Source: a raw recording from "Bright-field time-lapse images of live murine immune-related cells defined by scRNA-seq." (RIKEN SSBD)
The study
The depositors filmed single live mouse cells, then isolated each with an automated cell picker and assigned its type by single-cell RNA sequencing. One set covers three cell lines (T cell, leukemia, hematopoietic progenitor), the other primary blood cells (CD4+ T, CD8+ T and B cells).

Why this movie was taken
It is one of many recordings in a collection pairing a cell's label-free appearance with its sequenced type; it was not chosen for a particular event. This cell was typed as the hematopoietic progenitor line; the lines were apparently imaged as a mixture (inferred from the file name). No treatment or control is recorded; medium, temperature and substrate are unknown. Greyscale bright field, Nikon Ti2-E, 20x objective, one focal plane, no fluorescent marker: brightness is optical contrast and depends on focus. 30 frames, 1 min apart, 0 to 29 min. The field is 32 x 32 µm, enlarged 4x to 0.08 µm per pixel, with one fixed contrast and no averaging. The crop seems re-centred on the cell in each frame (inferred), so travel across the dish cannot be measured.

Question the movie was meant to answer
No specific question is recorded. For viewing: what do the cell's outline, size, edge contrast and internal texture look like over 29 min, and do any of them change?

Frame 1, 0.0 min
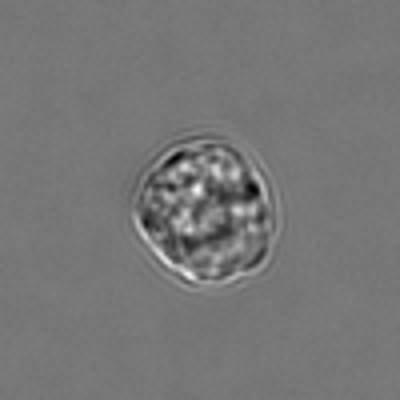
The system is one live mouse hematopoietic progenitor cell, from a line later identified by single-cell sequencing. Cells of this kind generally grow in suspension, with a large nucleus, a thin layer of cytoplasm rich in ribosomes and mitochondria, and a contractile actomyosin cortex under the membrane. Cortical tension rounds such a cell up, while local actin assembly or weak spots in the cortex let it ruffle or bleb. The recording asks how much of this activity a label-free view reveals over 29 minutes, and whether appearance can be matched to sequenced type.

At the start the cell is intact and rounded, about 11–12 µm across, with a sharp, continuous border suggesting that the membrane still separates cytoplasm from medium. Its cortex is not uniformly tense: the outline is slightly angular, with one flattened side and a shallow indentation setting off a low bulge, perhaps a small bleb or ruffle. No long protrusion or cleavage furrow is visible. The coarse interior mottling comes from refractive differences among organelles, probably mitochondria, vesicles and the nuclear surface, but the nucleus cannot be outlined with confidence. Nothing here suggests lysis, although a single frame cannot establish viability or cell-cycle stage.

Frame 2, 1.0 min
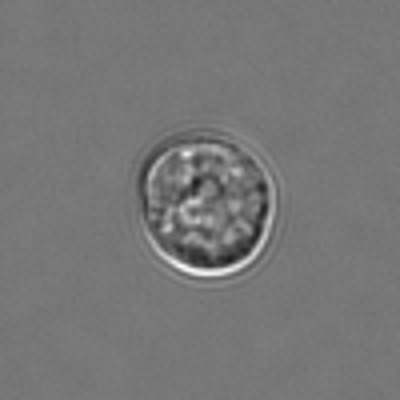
Within a minute the cell has rounded up. The flattened side, the corners and the small bulge with its indentation are gone, leaving a smooth, nearly circular outline about 10.5–11 µm across, slightly smaller than before. Myosin pulling on cortical actin, which evens out surface tension, could do this. Blebs in other cells rebuild an actin cortex and are drawn back over about 1–2 minutes [PMC4632591]. That leaves room for a bleb already retracting at the start, though its retraction fell between frames and a ruffle folding back would look the same.

On the opposite side, a thin, dark crescent now lies just outside the bright rim and ends at a faint notch. It may be a new shallow bulge or thin membrane sheet, or just the cell's edge lying out of focus.

The interior mottling is rearranged and softer, so individual organelles cannot be matched. Organelle movement, cell rotation or a focal shift could all contribute, and a focal shift could also account for the small decrease in diameter. The border remains continuous, with no sign of lysis.

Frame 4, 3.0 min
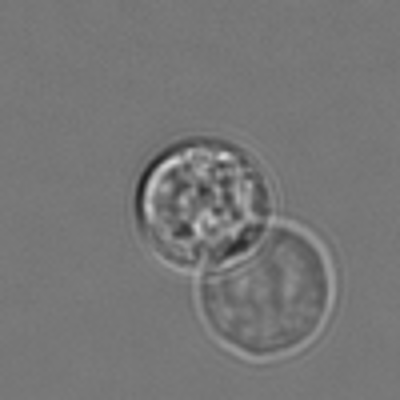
The progenitor cell keeps the rounded shape it reached at 1 min, about 10.7 µm wide, and its contents are as densely contrasted as before, so its cortex seems evenly tensed and nothing points to dilution by lysis. The pale, rounded body overlapping it is probably a second exposure mixed into the frame, not a bleb or an arriving neighbour.

The body is already about 11 µm across when first faintly seen at 2 min, which a growing bleb would not explain. By 3 min its rim is about twice as strong and its centre 1–2 µm farther away, at nearly unchanged size. Meanwhile the random grain of the empty background weakens, by about a tenth overall and a fifth on the body's side. Averaging two exposures would do that; a real second cell in one exposure would not. Overlapping fields are often blended this way when recordings are stitched [PMC5504007].

One cell recorded twice, about 8 µm apart, therefore fits best. The body has a blunt tip that the round progenitor lacks, so the cell would have changed shape or focus between exposures; a different cell is less likely but not excluded.

The earlier dark crescent faded and then returned broader, so it is more likely an optical edge than a membrane sheet.

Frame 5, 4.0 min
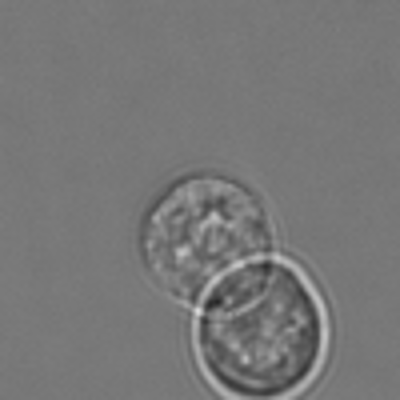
The progenitor shows no sign of failing: its apparent loss of edge and internal contrast is matched by the gain in the overlapping body, as expected if one cell's earlier exposure is fading out while a later one fades in. Contrast in the first outline has dropped by roughly a quarter to a third within this minute, while the rim of the second has more than doubled. The background grain has fallen by almost a quarter from its starting level, close to what averaging two exposures in comparable shares produces. Lysis, a bleb or a neighbour would leave that grain unchanged.

Both outlines can be followed through the overlap as nearly complete curves, with no open neck between them, and their centres stay about 8 µm apart in the same direction. They are therefore better not read as two cells touching or adhering.

The two outlines differ in shape. The fading one is round, about 11.6 µm across, and the stronger one is slightly oval with a somewhat flattened side, and their textures do not match. If they are one cell, its cortex or focal level differed between the exposures, so identity is likely but not proved.

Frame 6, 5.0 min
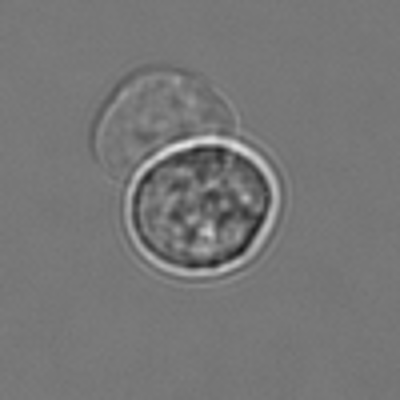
The cell is now shown mainly by the later of two mixed exposures: slightly oval, about 12.5 by 11.1 µm including the rim, with one flattened side and dense granular contents, so its cortex is probably unevenly tensed. Its border is continuous, with no bleb or furrow.

The pale outline beside it is probably the earlier exposure of the same cell. It lies on the same side as at 4 min, 6–7 µm away, and its internal contrast has roughly halved again while the strong rim has kept its place. The background grain, weakest at 4 min, has begun to recover, as it should when one exposure comes to dominate. The crop has re-centred on the stronger image, so no exchange of cells is needed.

On this reading the pale outline's lost organelle texture is not swelling, dilution or membrane failure, and the overlap says nothing about adhesion. The broad bright rim belongs to the later exposure, perhaps taken at a different focus or illumination, so it should not be read as a change in the cell's surface. Continuity of the cell is likely, but texture cannot confirm it.

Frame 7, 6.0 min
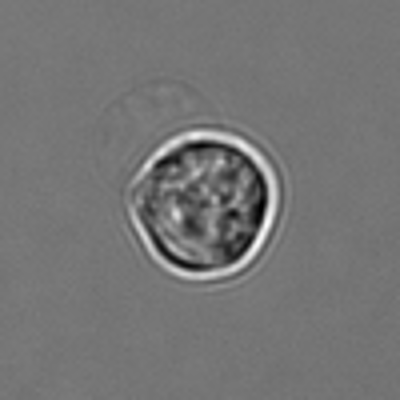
The cell has pushed or been pulled out into a blunt point on one side, so its cortex is no longer evenly tensed. Two nearly straight flanks now meet at this point, while the far side stays round and the cell is still about 12 µm across. Local actin assembly could push the membrane out, or a small adhesion to the substrate could tug it. No tether is visible. Curved bands beneath one flank may be a nuclear margin, a membrane fold or an edge fringe.

The pale outline has faded almost completely without moving far or clearly shrinking. The background grain is now nearly back to normal, and remains weak mainly on the side where the pale outline lies. This fits the last trace of an earlier exposure of the same cell far better than a neighbour lysing. The point happens to lie near the pale edge, but an image left by another exposure cannot pull on the cell, so a brief contact with a partner is not supported. The point itself is drawn in the dominant exposure, with a dark inner margin along its flanks, and is probably real.

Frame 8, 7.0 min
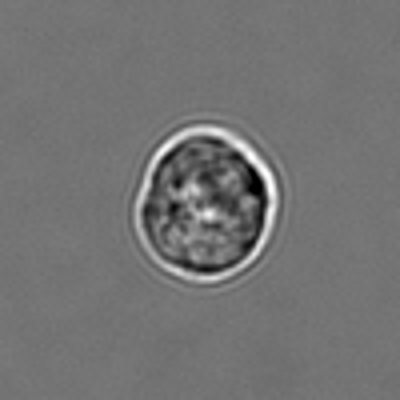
The cell has drawn its blunt point back in and is reshaping its cortex elsewhere. A shallow dent now lies near the old point, with a low bulge beside it, while a different flank has flattened and ends in a rounded corner. The cell is narrower along the former point's axis, about 11.4 by 12.5 µm including the rim. Myosin contraction after actin disassembly could retract a point this quickly, as could release from the substrate or rotation of the cell. Cortical actin in other cells typically turns over within tens of seconds [PMC6080608], so remodelling within the minute is plausible. A dark patch under the new corner may be organelle-poor peripheral cytoplasm or an effect of edge slope. The interior is still densely granular, with no sign of lysis.

The pale outline is gone and the background grain is back to full strength across the field. Both are expected once the recording no longer mixes two exposures, so nothing suggests that a neighbour drifted away or lysed. From here the shape can be read from one exposure.

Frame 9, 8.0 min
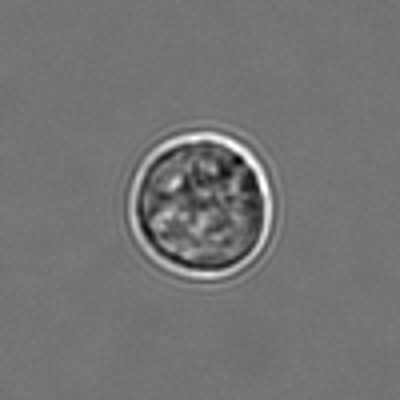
The cell has rounded up again, losing the dent, the low bulge and the rounded corner within one minute. It now measures about 11.4 by 11.8 µm including the rim, having shortened along its long axis while its width barely changed. A cortex regaining even tension, probably through myosin contraction and actin turnover, would do this. An elongated cell that rounds up at constant volume can also show a slightly smaller outline, so no water loss need be invoked. Rotation to a rounder view remains possible, but the rim is about as sharp as before, making a focal shift a weak explanation.

Recovery is not quite complete: one flank stays slightly flattened, and smaller dark patches persist beneath it although the corner has gone. This modestly favours a real difference in the peripheral cytoplasm over a corner-slope effect.

The granules are rearranged and cannot be matched individually. The dense contents and continuous border still give no sign of lysis, and the pale body has not returned.

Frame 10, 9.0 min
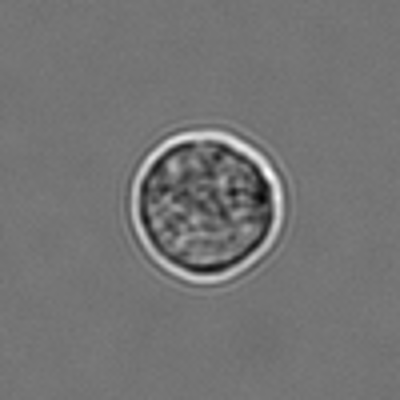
The cell has lost its even rounding, and its cortex is again unevenly tensed. The flank that stayed slightly flat at 8 min now dips slightly inward and ends in a low rounded shoulder, while other stretches of the border have straightened. Local cortical contraction beside a softer patch that bulges could produce this within a minute; rotation could also bring a new profile into view. The 8 min rounding was therefore brief.

The outline has also widened to about 12.1 by 12.2 µm including the rim. The cell may have flattened slightly or taken up water, but the rim is broader and the granules look finer and lower in contrast, so a focus change probably contributes. Neither swelling nor organelle remodelling is established.

The darkest patch again lies beneath the shoulder, as it did under the 7 min corner, which weakens my earlier preference for a lasting cytoplasmic difference over an edge-slope effect. The border is continuous and the contents remain dense, with no sign of lysis.

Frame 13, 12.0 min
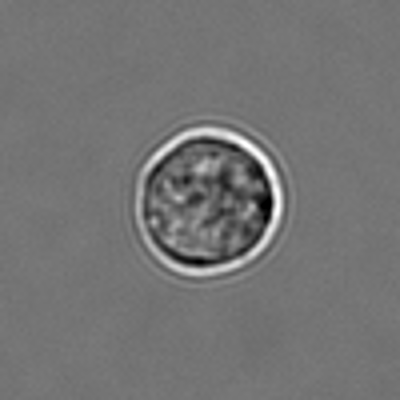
The cell keeps shifting where its cortex is tense and where it gives way, without building a lasting protrusion. By 10 min the inward dip has filled out and the low shoulder has become a blunt bend. At 11 min the opposite flank begins to flatten, and by 12 min it is nearly straight and ends in a rounded corner, while the old shoulder side is smoothly curved. Local myosin contraction and actin turnover could move the slack this way within minutes, though out-of-plane rotation remains possible.

A dark patch stays beneath the former shoulder, broadening at 11 min and sharpening at 12 min. Its fixed place while the flat flank changes sides argues against simple in-plane rotation. It does not need organelle-poor cytoplasm: the interior has tended to be darker toward this side of the field since 7 min, so uneven lighting could hold the shading in place while the cell changes.

The cell measures about 11.8 by 12.0 µm including the rim, so the earlier widening has not continued as swelling. Its granules look coarser, possibly through organelle movement or focus, and its border remains continuous.

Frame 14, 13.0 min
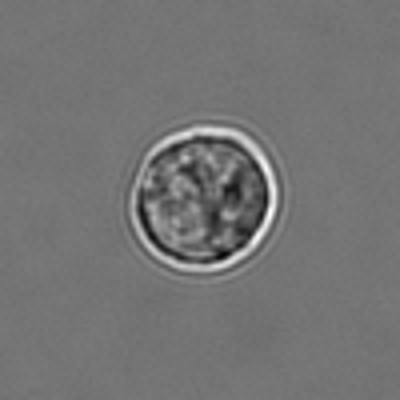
The cell has relaxed its flat flank and reorganised its contents, again without building a protrusion. The flank now bows outward, leaving only a small step in the rim near its former end, while the neighbouring stretch that was smoothly curved has straightened. Cortical slack thus seems to have moved a short way around the border, as local actomyosin contraction would allow. The cell is slightly oval along an oblique axis, about 11.4 by 12.1 µm including the rim, so its overall size is essentially unchanged.

The interior changed more. The dark patch beneath the border has gone, and a similar one lies 2–3 µm further in, with a smoother, granule-poor band between it and the rim. Ordinary organelle motion may be enough: vesicles and peroxisomes measured in other cells diffuse at a rate [PMC6125338] that would carry them about 0.7–1.2 µm in a minute, roughly the grain size seen here. The cell may instead have rolled out of plane, or the focal layer may have changed. Rounded paler areas on the opposite side could be nuclear lobes or organelle clusters, but neither can be outlined. The border stays continuous, with no sign of lysis.

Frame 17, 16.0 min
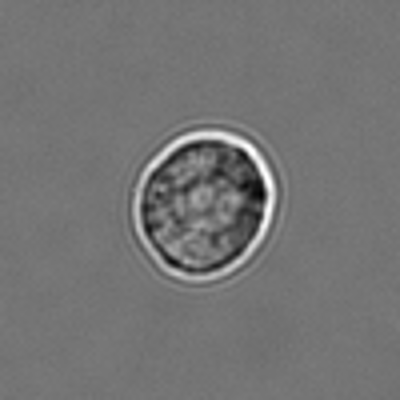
The cell became rounder once more and then lost that even shape, so its cortex seems to keep moving between uniform and patchy tension. By 14 min it was nearly circular, about 11.3 by 11.8 µm including the rim. At 15 min two flanks straightened and met at a blunt bend, and by 16 min the cell was oval, about 10.9 by 12.3 µm, with opposing flattened flanks. Local myosin contraction around a nearly constant volume could produce this; rolling of an already uneven cell could too. No lasting protrusion or cleavage furrow formed, so the elongation is not evidence of division.

The interior texture was replaced at each minute, while the outline kept part of its shape and its long axis stayed nearly the same. Rolling should change both together, so it is not the best explanation for the texture alone. Organelles jostling by about the width of a grain within a minute, or a changed focal layer, would do it. Rounded paler areas now lie centrally among darker granules, perhaps part of the nucleus, but no nuclear boundary can be traced. The border stays continuous and the contents dense, with no sign of lysis.

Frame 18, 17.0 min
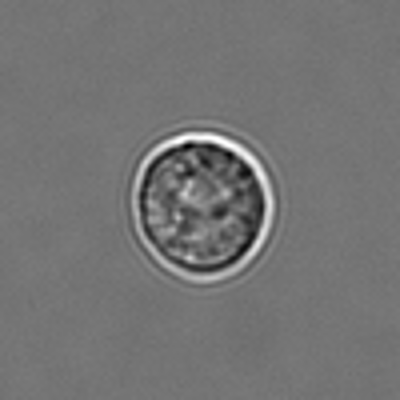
The cell has evened out most of its cortical tension but kept a slight oval shape, about 11.3 by 12.1 µm including the rim, so this is only partial rounding. The two opposing flattened flanks now bow outward, while the stretch that held the blunt bend has straightened, leaving a weaker bend further round the border. Slack passing along the cortex through local actomyosin contraction would fit. The bend and a dark patch near the rim both seem displaced in the same direction, so some in-plane turning may contribute, but they moved by different amounts and the cell has not simply rotated as a rigid body.

The rounded paler areas at the centre have broken up into a patch bordered by small bright and dark granules. That weakens my suggestion that they were part of the nucleus, since a nucleus should persist unless the cell rolled or the focal layer changed. The border remains continuous, with no furrow or sign of lysis.

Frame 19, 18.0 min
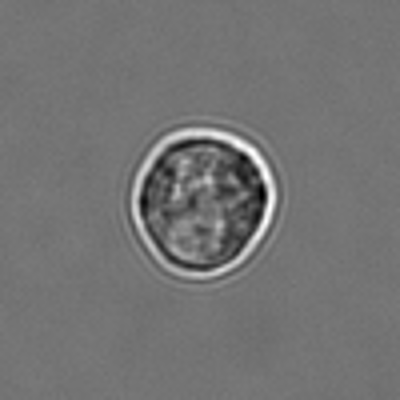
The cell has again lost its partial rounding, and its cortex is pulling unevenly around much of the border. The flank that was smoothly bowed at 17 min is now nearly straight, and it meets the neighbouring stretch at a new blunt corner. The upper flank on the opposite side has also straightened, while the stretch already straight at 17 min remains so. Several patches of actomyosin contracting at once, with softer cortex bulging between them, could produce these facets within a minute; rolling of an uneven cell could too. Including the rim, the cell measures about 11.5 by 12.2 µm, essentially unchanged, so it has reshaped without evident swelling or shrinkage.

The granules are rearranged again. A paler, finer-textured area now lies off-centre, with darker contents between it and the cornered side. This could be nucleus beside organelle-rich cytoplasm, but it has no traceable boundary and has appeared only now. No furrow, lasting protrusion or break in the border is visible.

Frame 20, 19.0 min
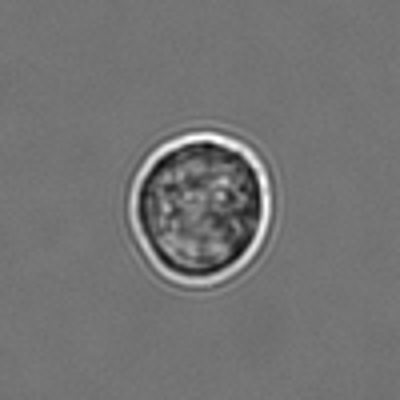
The cell has released the blunt corner it formed a minute ago, and that side now bows outward smoothly, so the corner was a brief cortical deformation, not the start of a protrusion. Fading local myosin contraction would let the flank relax this way, although a slight roll could also hide a corner. Tension is still uneven: the upper flank that straightened at 18 min keeps a shallow flattening with a small kink, and the opposite lower flank remains nearly straight. The cell measures about 11.2 by 12.3 µm including the rim, marginally narrower and no longer, a change too small to call elongation or volume loss.

The contents have again changed their pattern, with small bright and dark granules now scattered across the middle. Paler material persists only as a band near the lower border and the dark side is less distinct, which weakens the suggested nucleus beside organelle-rich cytoplasm. No furrow or break in the border is visible.

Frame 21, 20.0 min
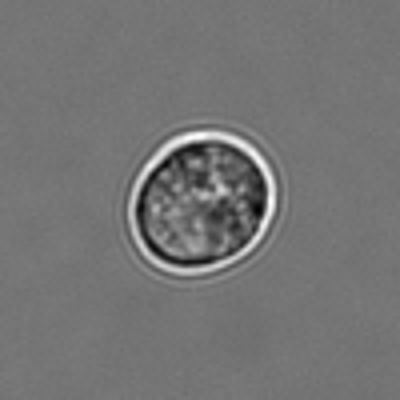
The cell has kept its slightly oval shape but now stretches along a different axis, so tension in its cortex is still uneven but distributed differently. Including the rim, it measures about 10.8 by 12.2 µm, much as at 19 min, while the long axis has swung by roughly 35°. The small kink has smoothed out, and two nearly opposite flanks, at the upper left and lower right, are now flattened. Actomyosin contraction shifting around the cortex could do this at nearly constant volume.

The cell could also have turned in the plane, because similar dimensions and flattened flanks persist. The contents do not clearly follow, though: the darker side stays in nearly the same place while the outline turns, and individual granules cannot be matched. Cortical reshaping, perhaps with some rolling, therefore fits better than rigid rotation.

Paler, finer texture still lies toward the lower border, without a traceable nuclear edge. The border is continuous, with no furrow, protrusion or sign of swelling.

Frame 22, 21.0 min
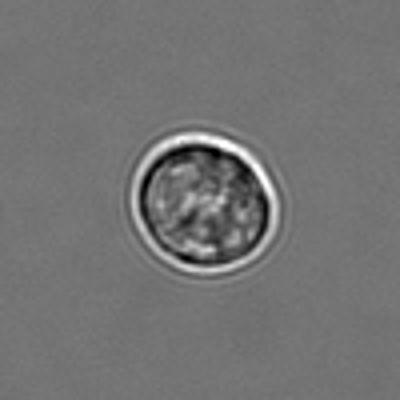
The cell has shifted its cortical tension again: the two flanks that were flattened a minute ago now bow outward, while the pair between them has flattened. The new upper-right flank is the straighter and ends at a blunt bend. The long axis has therefore swung by about 75°, yet the cell still measures about 11.0 by 12.1 µm including the rim, so it has been reshaped with little apparent change in size.

Fresh actomyosin contraction along one axis while the other relaxes would fit, but a turn of the whole cell would look similar. The contents lend that turn no clear support: bright granules remain near the centre and the paler lower band persists, but no in-plane turn brings the two patterns into register.

The granules now look coarser, with elongated bright clumps and a smoother area toward the upper left. Clustered organelles, rolling or a focus change could each cause this, and no nuclear edge is visible. The border stays continuous, without a furrow or bleb.

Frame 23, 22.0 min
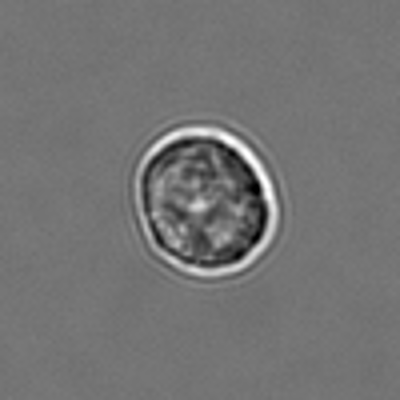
The cell has become more faceted while keeping its size, so its cortex is probably being pulled at several places at once. The flat upper-right flank has persisted and lengthened, still ending at the blunt bend near the right side. The left border has newly straightened and meets the lower-left stretch at another blunt corner, and the lower-right border has also flattened. The cell still measures roughly 11.2 by 12.2 µm including the rim, so this is reshaping without evident swelling. A local actomyosin contraction that outlasts a minute could hold the first flank while newer contractions form the other facets. That persistence makes another large in-plane turn unlikely, though rolling could still add facets.

A bright cluster remains near the centre, but it is more compact, and the paler lower band has split around a darker wedge. Organelle movement, rolling or a focus change could do this. A small, very dark patch beneath the flat flank may be only an edge effect. No furrow, bleb or break in the border is visible.

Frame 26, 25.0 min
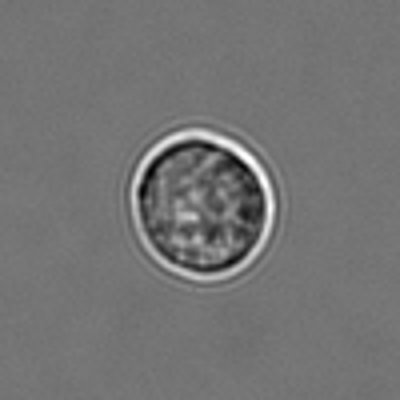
The cell briefly evened out its cortical tension, then pulled out again along much the same axis. By 23 min most of the facets and blunt corners had relaxed into a nearly circular outline, about 11.3 by 11.5 µm including the rim. At 24 min several flanks straightened again, and by 25 min most of them had bowed outward, leaving a slight oval of about 11.3 by 12.2 µm. Its long axis lies within about 20° of that at 22 min, and the outline hardly changed from 24 to 25 min, so the deformation is not redrawn at random every minute.

One site did not fully relax. The flank that was flat at 21–22 min keeps a small kink, which lies further along the border at 24 min and becomes a shallow dip beside a blunt crest by 25 min. A patch of actomyosin contraction lasting several minutes and creeping along the cortex could do this. Rolling could also shift the kink, but should have altered the rest of the outline more.

Dark patches persist on the side near this flank, set slightly inside the rim, but fixed uneven lighting could keep that side dark. The other granules change pattern every minute and cannot be tracked. The border stays continuous, without a bleb or furrow.

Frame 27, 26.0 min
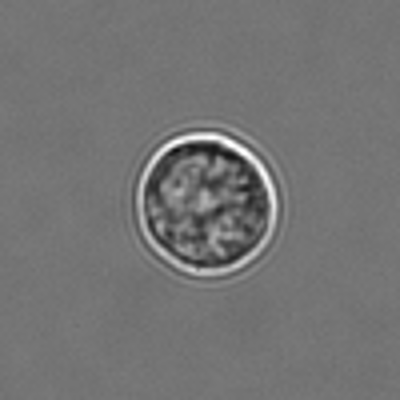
The cell has shortened back toward a rounder shape, but one site on its cortex has not let go. Including the rim, it measures about 11.0 by 11.5 µm, having lost most of its extra length with little change in width. Even cortical tension would shorten it, but at constant volume it should then have widened or thickened. It may have thickened out of the focal plane, and the slightly thinner rim suggests that a focus change also trimmed the outline. Rolling to a less elongated view would look similar.

The shallow dip on the upper-right flank has largely filled out, yet the kink at its upper end stays in almost the same place. The kink therefore did not keep creeping this minute, which weakens my idea of a steadily travelling contraction; a held local contraction or surface fold would fit. Both lower flanks have newly straightened toward a blunt bottom, so tension remains patchy.

Inside, a dark, granule-poor band about 1 µm wide now lines the upper border, next to a paler area with a curved edge. This could be a nuclear lobe beneath thin cytoplasm, but the edge is incomplete and new, so rolling or focus may have exposed it. No bleb or furrow is visible.

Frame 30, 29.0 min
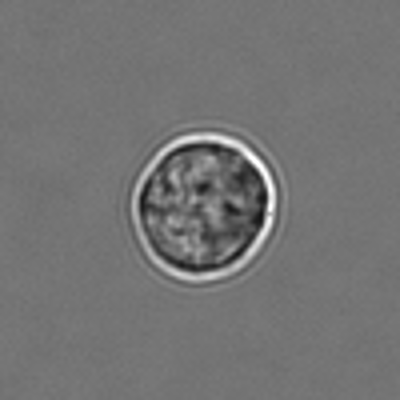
The cell ends the recording as it has spent most of it, reshaping its cortex without a lasting protrusion or furrow. The persistent kink smoothed out by 27 min, when the cell was close to circular apart from a blunt corner at the left. A straight upper-right flank and new corner appeared at 28 min, with a shallow dip at the bottom. By 29 min the dip had filled, the upper-left and lower-right flanks had straightened, and the long axis had swung by about 70°, the largest reshaping of this interval. The upper-right side has deformed repeatedly since 21 min, which suggests a favoured site of actomyosin contraction, though a rolling, uneven cell could mimic this.

The dark upper band and curved pale edge seen at 26 min vanished within a minute, weakening my nuclear-lobe suggestion. A dark patch right of centre recurs from 27 to 29 min, but it cannot be identified.

The cell now measures about 11.1 by 12.0 µm including the rim, within its earlier range. Its continuous border and dense contents give no sign of lysis, yet neither viability nor type can be read from appearance alone.

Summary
A hematopoietic progenitor cell in suspension is generally rounded by tension in an actomyosin cortex, and local differences in that tension, or in membrane slack, deform it. The angular, slightly bulged cell at 0 min became smoothly round by 1 min. From 2 to 6 min a pale outline of similar size overlapped it. This was most likely the same cell in two blended exposures: one outline faded as the other strengthened, and the background grain fell by almost a quarter at 4 min and then recovered. A neighbour, a giant bleb, lysis or adhesion is not needed to explain it.

The cell formed a blunt point at 6 min and lost it by 7 min. It then alternated between nearly round (8, 14, 23 and 27 min) and faceted or oval (12, 16, 18, 20–22 and 25 min). Each outline resembled the next minute's only moderately and had lost resemblance by about 8 min, although one deformation held from 21 to 26 min with a brief relaxation. Shifting cortical contraction at nearly constant volume could explain this, as could an uneven cell rolling. It finished slightly oval, without a cleavage furrow, lasting protrusion or evident lysis. Its nucleus was never securely identified.

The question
The movie answers partly. Outline changed clearly: pointed at 6 min, nearly circular at 23 and 27 min, oval at 16, 20 and 22 min and slightly oval at 29 min. Size showed no sustained trend, staying about 11–12.5 µm including the rim after 5 min. Edge contrast rose from a thin border to a broad bright rim between 2 and 6 min, but this came with the later exposure and is not evidence of a change in the cell. Internal texture stayed dense and granular, yet patterns one minute apart matched hardly better than patterns nine minutes apart, even allowing for in-plane turning. Ordinary organelle motion, estimated from vesicle and peroxisome diffusion in other cells [PMC6125338], would move them about 0.7–1.2 µm in a minute and could cause this, as could focus or rolling. Identity across 2–6 min is likely but unproved, and viability and type cannot be read from these images. Three other recordings of the same line show cells ranging from similarly faceted to strongly lobed, so this shape is not a signature of the type.

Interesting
First, one flank deformed repeatedly from 21 to 28 min, including a kink lasting several minutes. It could be a favoured contraction site, as in early polarity, but the opposite side had also flattened repeatedly from 11 to 16 min; confidence is low. Imaging labelled actin and myosin in 3D every few seconds, with and without a myosin inhibitor, would separate contraction from rolling.

Second, from 24 to 25 min the outline stayed nearly the same while the contents changed pattern. Organelles may be stirred inside a cell that is not rolling, perhaps by myosin; a focal shift could look similar, and confidence is low to moderate. Faster focal stacks with labelled mitochondria, with and without a myosin inhibitor, would test this.

Third, the interior was darker toward one fixed side of the field through most of 7–29 min, the side where the rim was also brighter, although texture turned over. It had no such steady direction at 0–3 min, before the later exposure took over. Uneven lighting is therefore more likely than organelle polarity; confidence is moderate. Rotating the sample or viewing the uncropped, unblended frames would decide.

